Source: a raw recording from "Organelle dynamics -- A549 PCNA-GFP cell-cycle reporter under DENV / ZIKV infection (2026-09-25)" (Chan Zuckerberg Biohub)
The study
Live A549 human lung adenocarcinoma cells, endogenously tagged with PCNA-GFP, were left uninfected or infected with Dengue or Zika virus at MOI 5 (70,000 cells seeded per well) and imaged in 3D on the mantis correlative label-free and light-sheet microscope. PCNA-GFP is a cell-cycle reporter that marks DNA replication foci in S phase.

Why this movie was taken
It is one of 33 fields of the Dengue well, in a collection that also has 33 uninfected (C2) and 33 Zika (C4) fields; it was not chosen for what it shows and may be uneventful. Left: PCNA fluorescence (white), an archive projection that may not span the cells' whole depth, reduced in size, gamma 0.55, brightest parts can saturate. Right: label-free phase of the same field, one plane. No channel reports which cells are infected. 0.227 µm per pixel; 91 frames, 30 min apart, 3 h to 48 h after infection, so virus was added before the first frame. Contrast is fixed; bleaching, drift and focus are uncorrected. Fields of one well can overlap and are not independent replicates.

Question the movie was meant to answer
How, if at all, do the PCNA-GFP signal, cell-cycle progression and cell appearance change over time in a culture exposed to Dengue virus?

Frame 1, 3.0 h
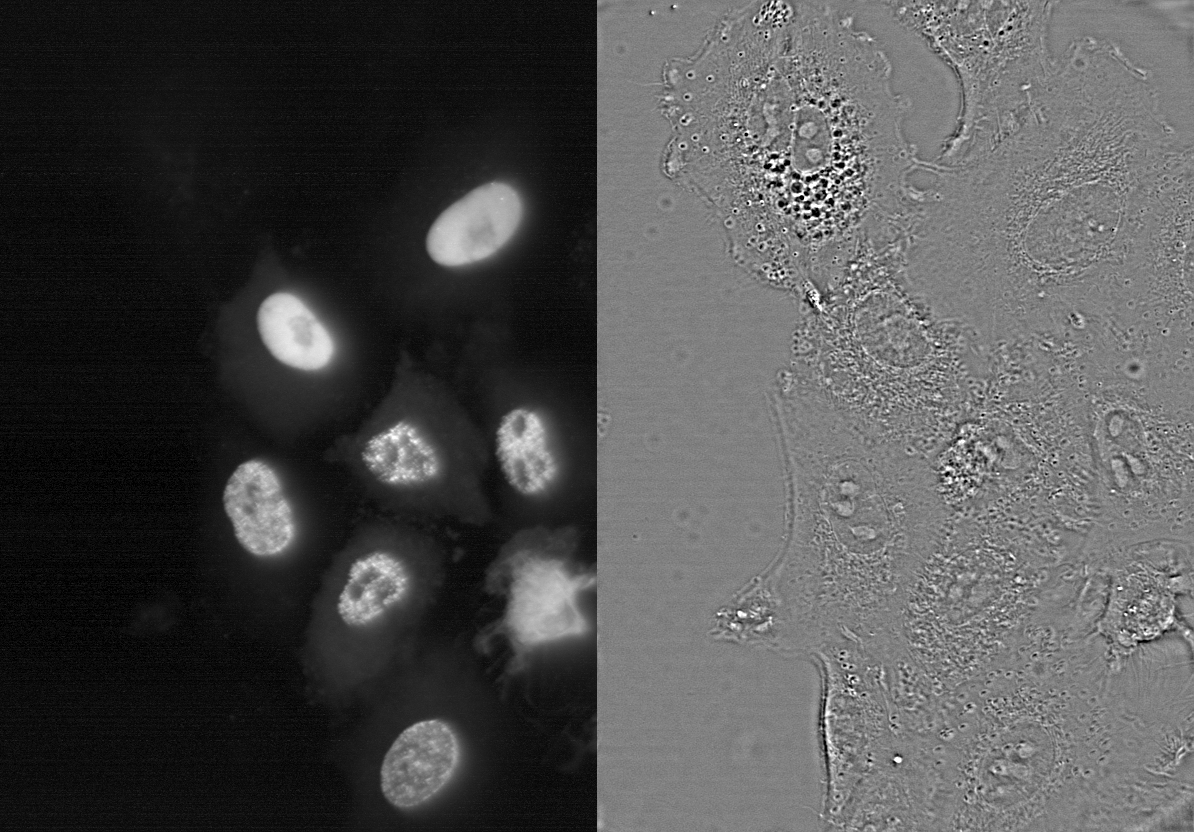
These A549 cells carry GFP on PCNA, the sliding clamp that holds DNA polymerase on its template. In G1 and G2 PCNA spreads through the nucleoplasm. In S phase it gathers at replication sites, whose pattern shifts from many fine foci to fewer, coarser ones. Dengue is an RNA virus that replicates on ER membranes in the cytoplasm, so any effect on the nuclear cycle would be indirect, through stress, innate signalling or cell death. At 3 h, entry and first translation are probably only beginning, so this frame serves as an early reference, though not an uninfected one.

The cells are cycling asynchronously at the edge of a flat sheet. Five nuclei are replicating DNA: the lowest one and the one nearest the open edge have many evenly spread fine foci, the other three uneven clusters around dark nucleoli. One frame cannot rank them, because uneven clusters may mark recent S-phase entry as well as a later stage, and none shows the few large foci of late S. Two nuclei are smooth and bright, so not in S; G2 is plausible, but G1 cannot be excluded. One compact cell has PCNA throughout its body and ragged processes, so it may be rounding for mitosis, re-spreading or dying. Most of the sheet, including a large cell packed with vesicles or lipid droplets, shows almost no PCNA-GFP; low signal alone cannot separate quiescence from poor expression of the tag. Nothing here identifies infected cells.

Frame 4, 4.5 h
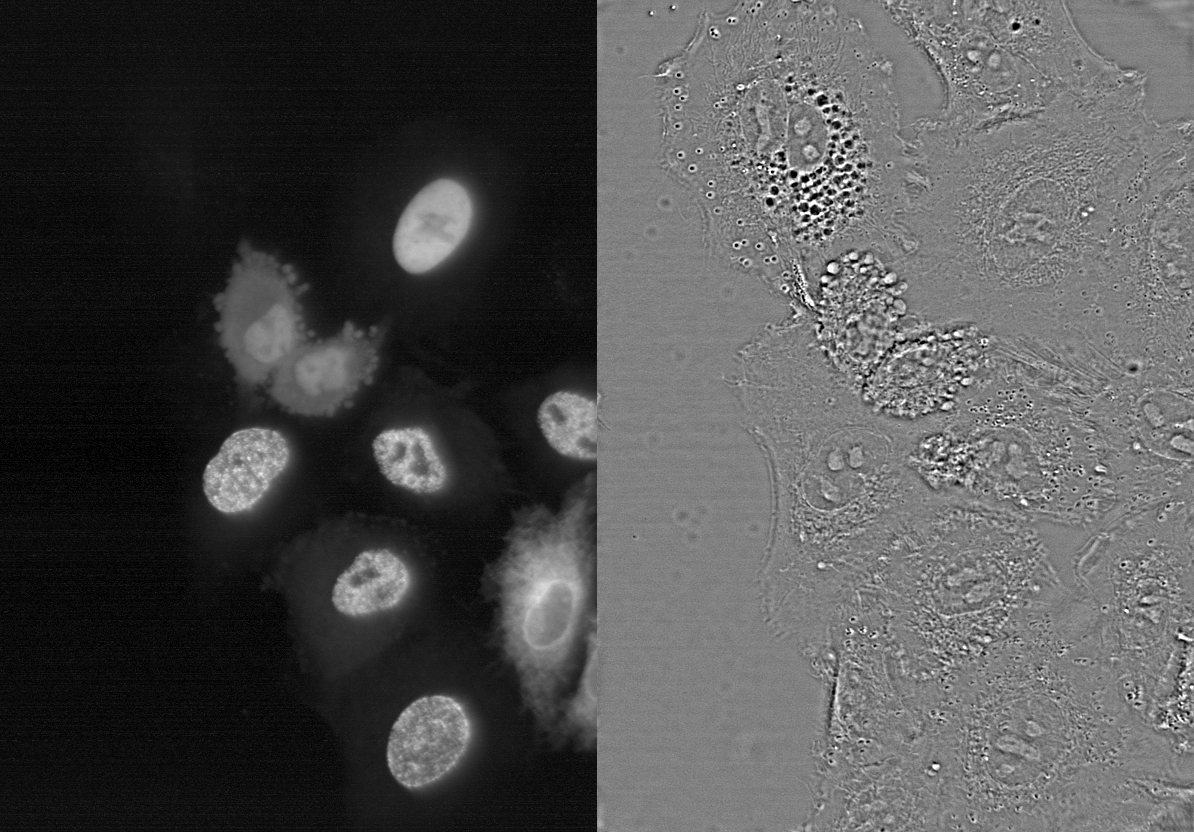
One of the two cells with smooth nuclei was in G2: it completes mitosis within about an hour. By 3.5 h it has rounded up and its PCNA is diffuse throughout, as expected once the nuclear envelope opens. By 4.0 h it has split into two daughters, whose re-formed nuclei already hold more PCNA than the cytoplasm. That difference is still modest at 4.5 h, about twofold, so import is probably incomplete. Their blebs fit a contractile cortex re-spreading after division, though blebbing that persists would raise the possibility of death.

The other smooth nucleus has not divided. All five S-phase nuclei keep their foci, as expected of a phase lasting hours; the one nearest the open edge now has more distinct spots.

The compact cell has respread by 3.5 h around an intact nucleus, so it was not dying. Unlike the new daughters, it keeps its PCNA signal mainly in a reticular zone around the nucleus, with a bright nuclear rim and a dimmer interior; a similar bright cell lies beside it at the edge of the field. The cause is unclear. Nothing here shows a Dengue effect on the cycle.

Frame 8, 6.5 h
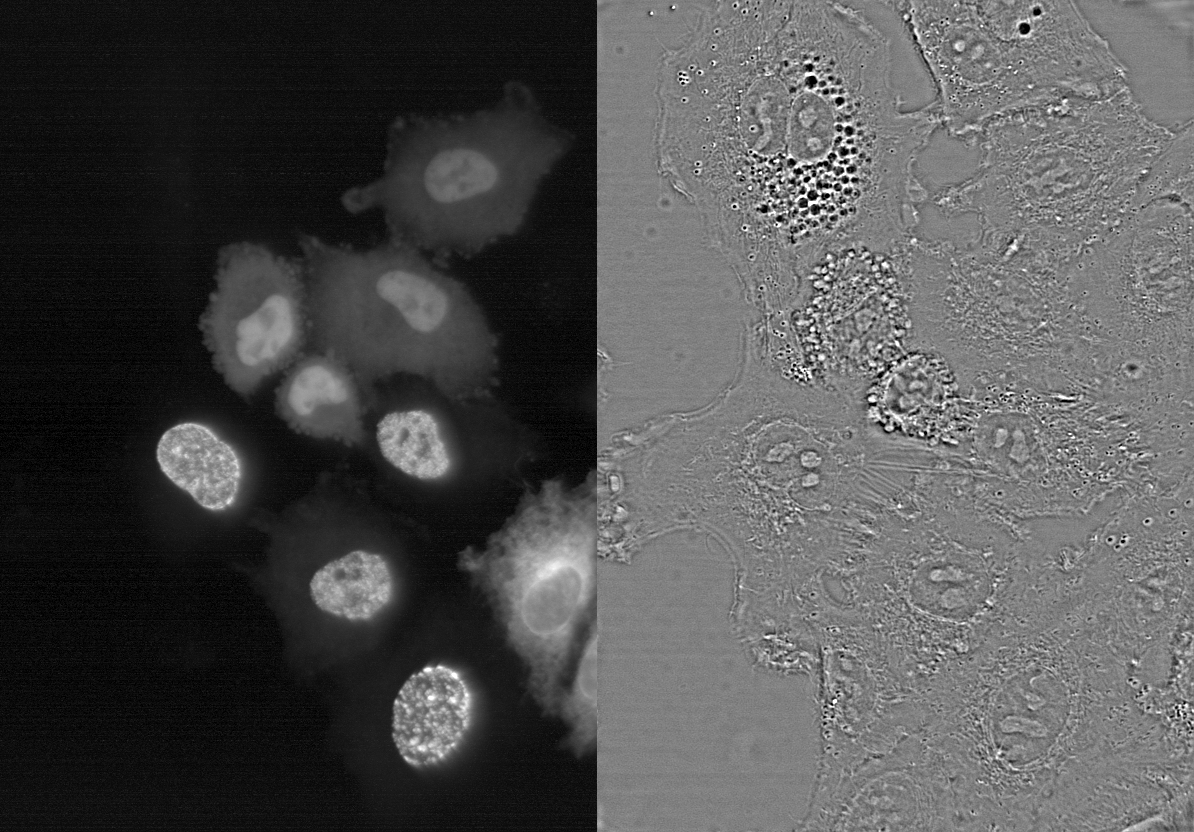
The second smooth nucleus was also in G2. By 5.0 h its cell has rounded up, anchored by retraction fibres, with PCNA released throughout the cell; by 5.5 h it has split in two, and by 6.0 h both daughters are flat with re-formed nuclei. Their PCNA is diffuse and still partly cytoplasmic, fitting early G1 with incomplete re-import. G2 cells can therefore still divide here, though their infection status is unknown.

The first daughters remain blebbed more than two hours after dividing, and the lower one has contracted by 6.5 h. Slow re-spreading has become less convincing; stress or early death is possible, but both nuclei are intact.

Replication advances: the lowest nucleus now has fewer, brighter foci, and the one by the open edge gains a PCNA-rich rim, as expected when peripheral heterochromatin replicates in mid-S. The nuclei with dark nucleoli keep a finer texture, so they are probably earlier in S than these two. One of them has left the field.

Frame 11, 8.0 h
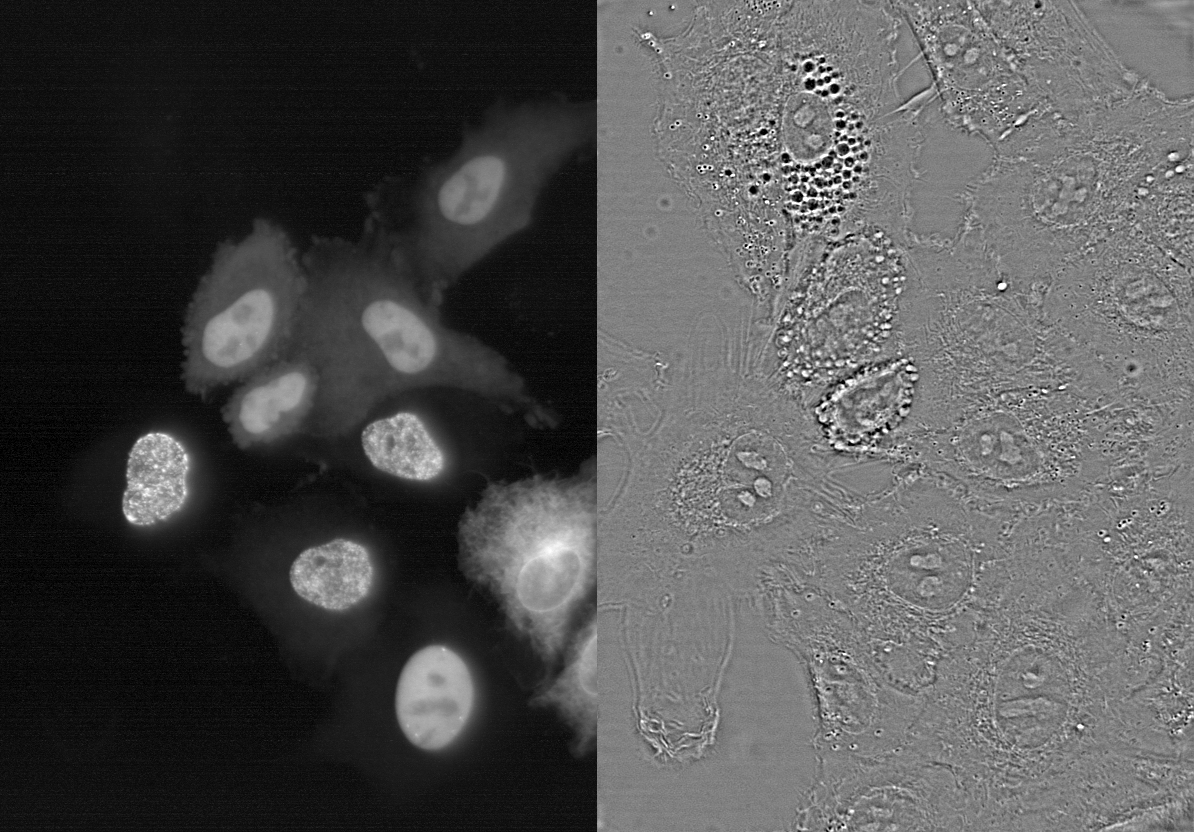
The lowest cell finishes almost all of its DNA replication and enters G2. At 7.0 h its PCNA is packed into large, bright, well-separated foci, the late-S pattern of the last heterochromatin to replicate. By 7.5 h the foci are nearly all gone and PCNA fills the nucleoplasm smoothly around dark nucleoli, leaving a few tiny spots that may be final replication or repair sites. The abrupt change fits clamps being unloaded as the last forks finish. This cell went from fine foci at 3 h to the end of S in about 4.5 h, with no sign of stalling.

The open-edge nucleus keeps its PCNA-rich rim and is still in mid-S, and the two finer-textured nuclei also keep replicating.

The second pair of daughters spreads and elongates, with diffuse nuclear PCNA typical of G1. In the first pair, the upper daughter flattens and its nucleus enlarges, so early death now looks less likely, although both remain blebbed. At the free margin, a cell pushes out a ruffled lamella.

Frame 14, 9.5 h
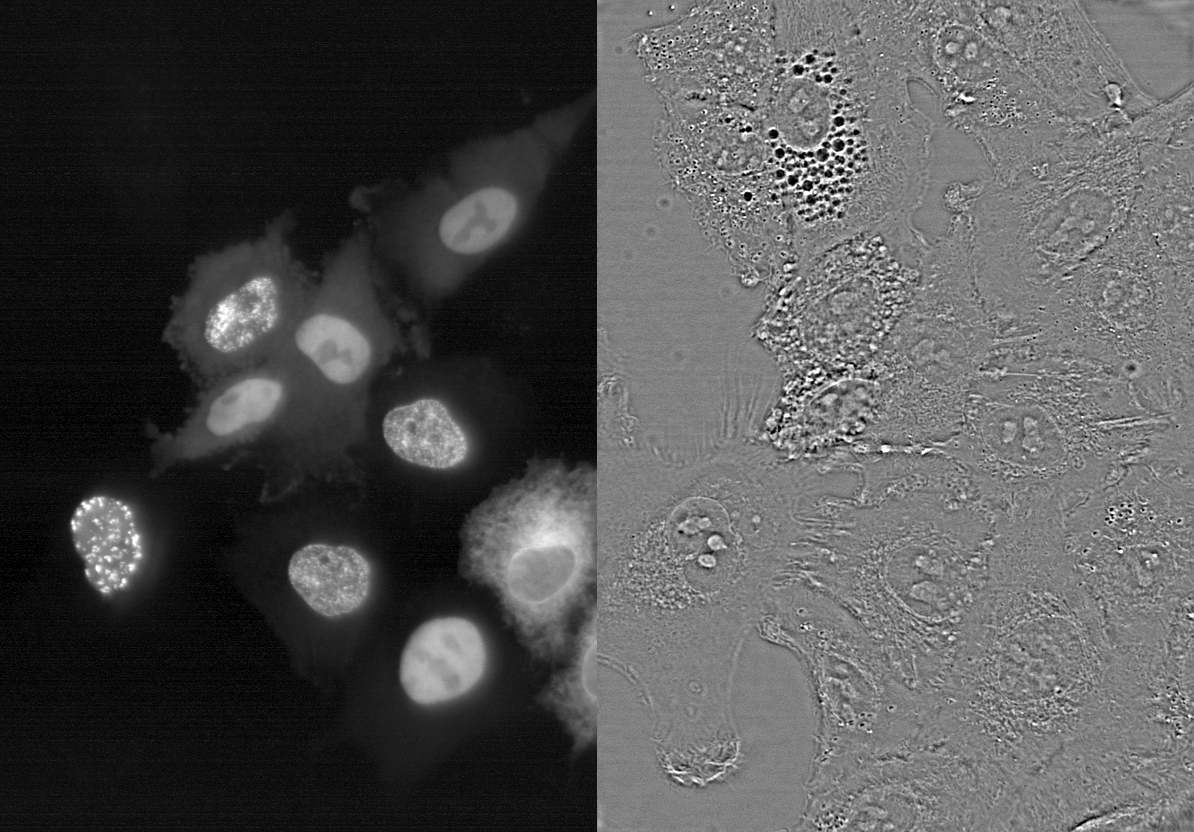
A newborn cell begins assembling replication sites: the upper daughter of the first division, still blebbed, shows faint PCNA spots at 8.5 h and many bright, uneven clusters by 9.5 h. About five hours after division, this most likely marks S-phase entry after a short G1, although the patchy pattern leaves DNA repair foci possible. Its sister stays diffuse, as in G1, but flattens and extends a process, further weakening the case for early death.

The open-edge nucleus moves from mid to late S as its PCNA condenses into large, separated foci. The lowest nucleus loses its last spots, supporting G2, while the two finer-textured nuclei keep replicating.

Beside the vesicle-packed cell, a nearly PCNA-GFP-negative neighbour rounds up by 8.5 h and has divided by 9.0 h; two nuclei are visible by 9.5 h. A cell with little tagged PCNA can therefore be cycling, so low GFP here more likely reflects poor expression of the tag than quiescence. No cycle arrest is evident.

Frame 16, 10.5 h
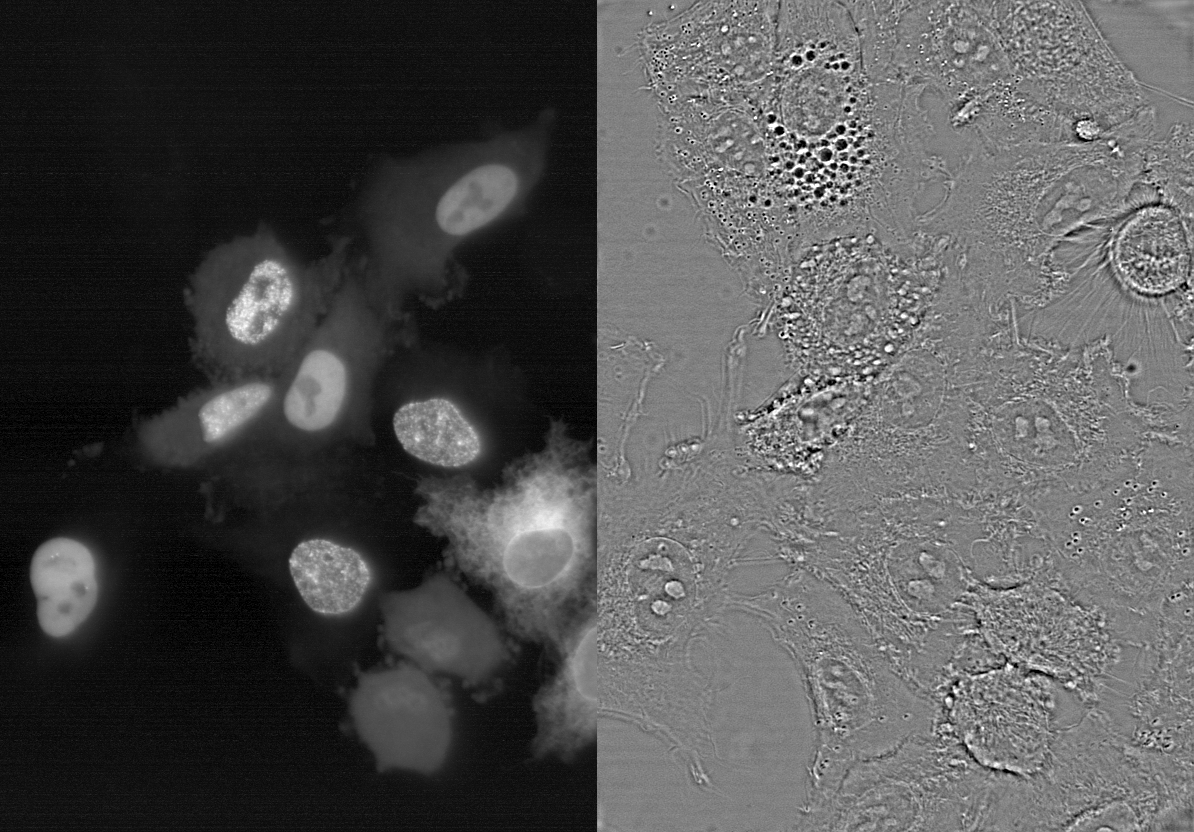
The lowest cell divides, completing the sequence followed since 3 h. It stays in G2 for about two and a half hours after its last large foci cleared. By 10.0 h it has rounded up on retraction fibres, with PCNA released throughout the cell, and by 10.5 h it has split. Both blebbed daughters still hold mostly cell-wide PCNA, with only a faint nuclear excess in the upper one, so import is just starting.

The open-edge nucleus finishes bulk replication: its large late-S foci disappear within 30 minutes, leaving smooth PCNA and a few tiny spots, as expected on entering G2.

The lower daughter of the first division now gains fine foci in its indented nucleus, about 6.5 hours after birth. Following its sister, this favours S-phase entry over DNA repair in both. The second pair stays diffuse, as in G1, and the two finer-textured nuclei keep replicating.

At the right, a nearly GFP-negative cell rounds up, probably for mitosis. Cycling continues at 10.5 h, with no visible block, although infection status remains unknown.

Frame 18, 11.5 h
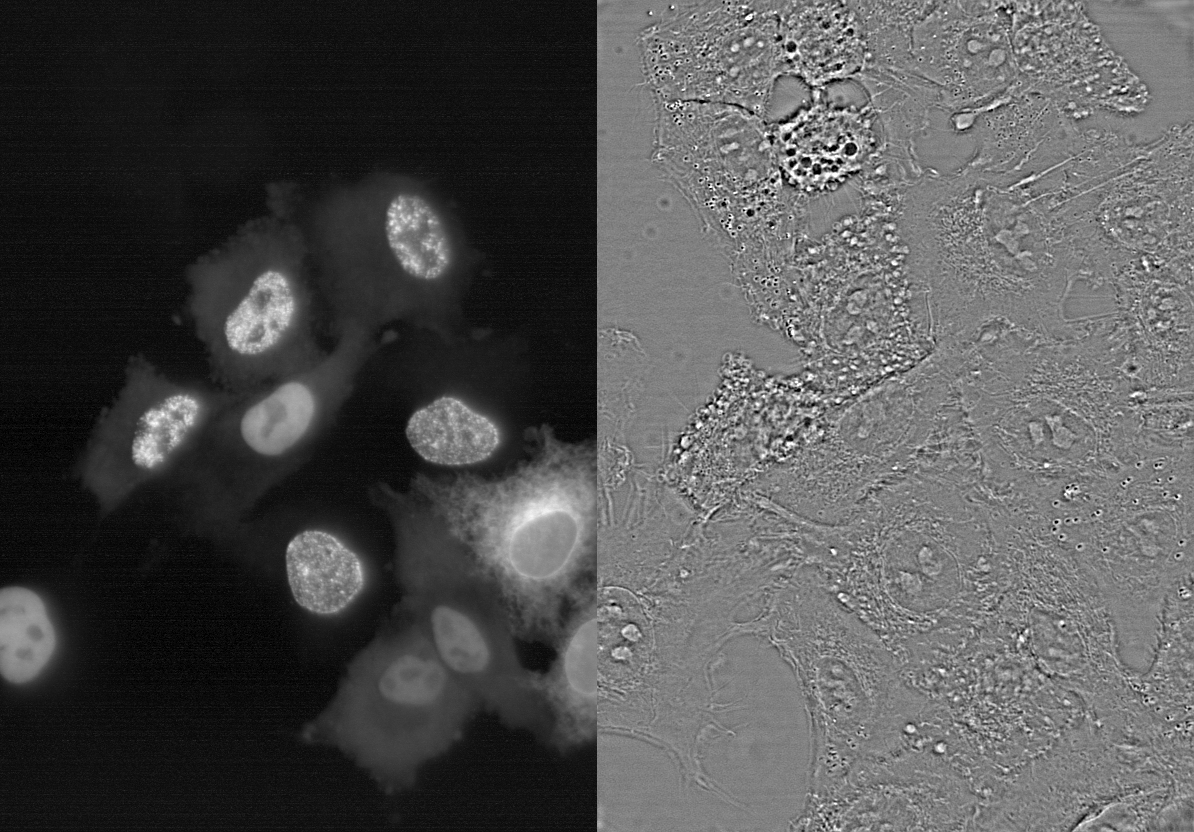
The vesicle-packed cell divides despite its near-absence of tagged PCNA: it rounds up on retraction fibres by 11.0 h and has split by 11.5 h, with droplets in both daughters. This rules out the lasting quiescence suggested at 3 h; low tag expression is likelier. The rounded cell at the right has also flattened, and two neighbouring nuclei now lie there, so it probably divided too.

A third newborn enters S phase. The upper daughter of the second division has smooth PCNA at 10.5 h, spots at 11.0 h and distinct foci by 11.5 h, about six hours after birth. Its sister remains diffuse, fitting a longer G1. Both first-division daughters keep replicating.

The lowest cell's daughters spread and concentrate PCNA in their re-formed nuclei, showing that import is progressing. The open-edge nucleus stays smooth, consistent with G2.

The two finer-textured nuclei have held foci for at least 8.5 hours. Their S phase may be slow, but they were already replicating at 3 h, so this cannot be attributed to Dengue.

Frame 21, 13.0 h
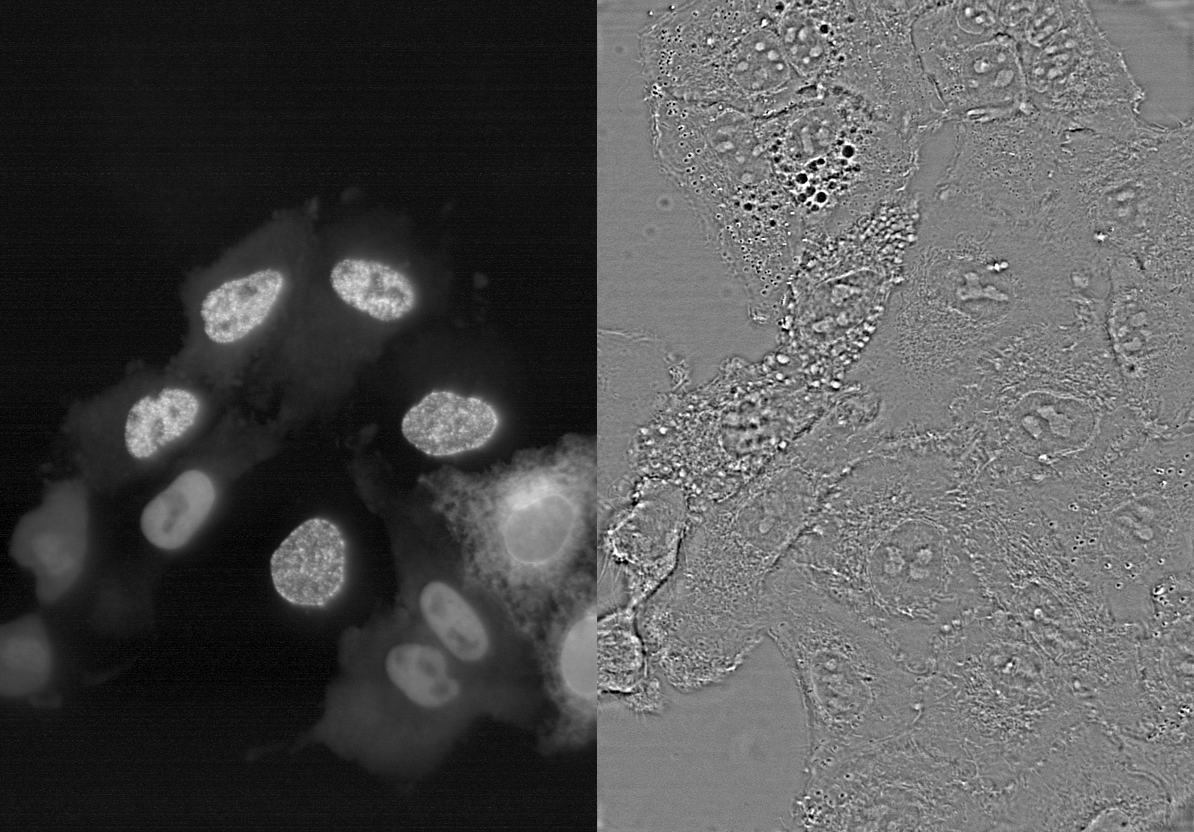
The open-edge cell completes mitosis about two and a half hours after its late-S foci cleared, a G2 similar in length to the lowest cell's. By 12.5 h PCNA fills the whole cell, which is held by retraction fibres, and by 13.0 h it has divided. The upper daughter shows only a faint nuclear excess, so import is just starting.

The three replicating newborns move further into S: their uneven clusters give way to denser, more evenly spread foci, probably as more origins fire. Both first-division daughters do this despite persistent blebbing. The remaining second-division sister stays smooth, so its G1 now exceeds seven hours, and S-phase entry differs between sisters.

The two slower nuclei gain a clearer PCNA-rich rim, suggesting they are reaching mid-S. After ten hours with foci, they look slow rather than stalled.

The lowest cell's daughters re-import more PCNA and stay smooth, as in G1, while the vesicle-packed cell's daughters flatten around intact nuclei. Nothing points to a Dengue-induced block by 13 h.

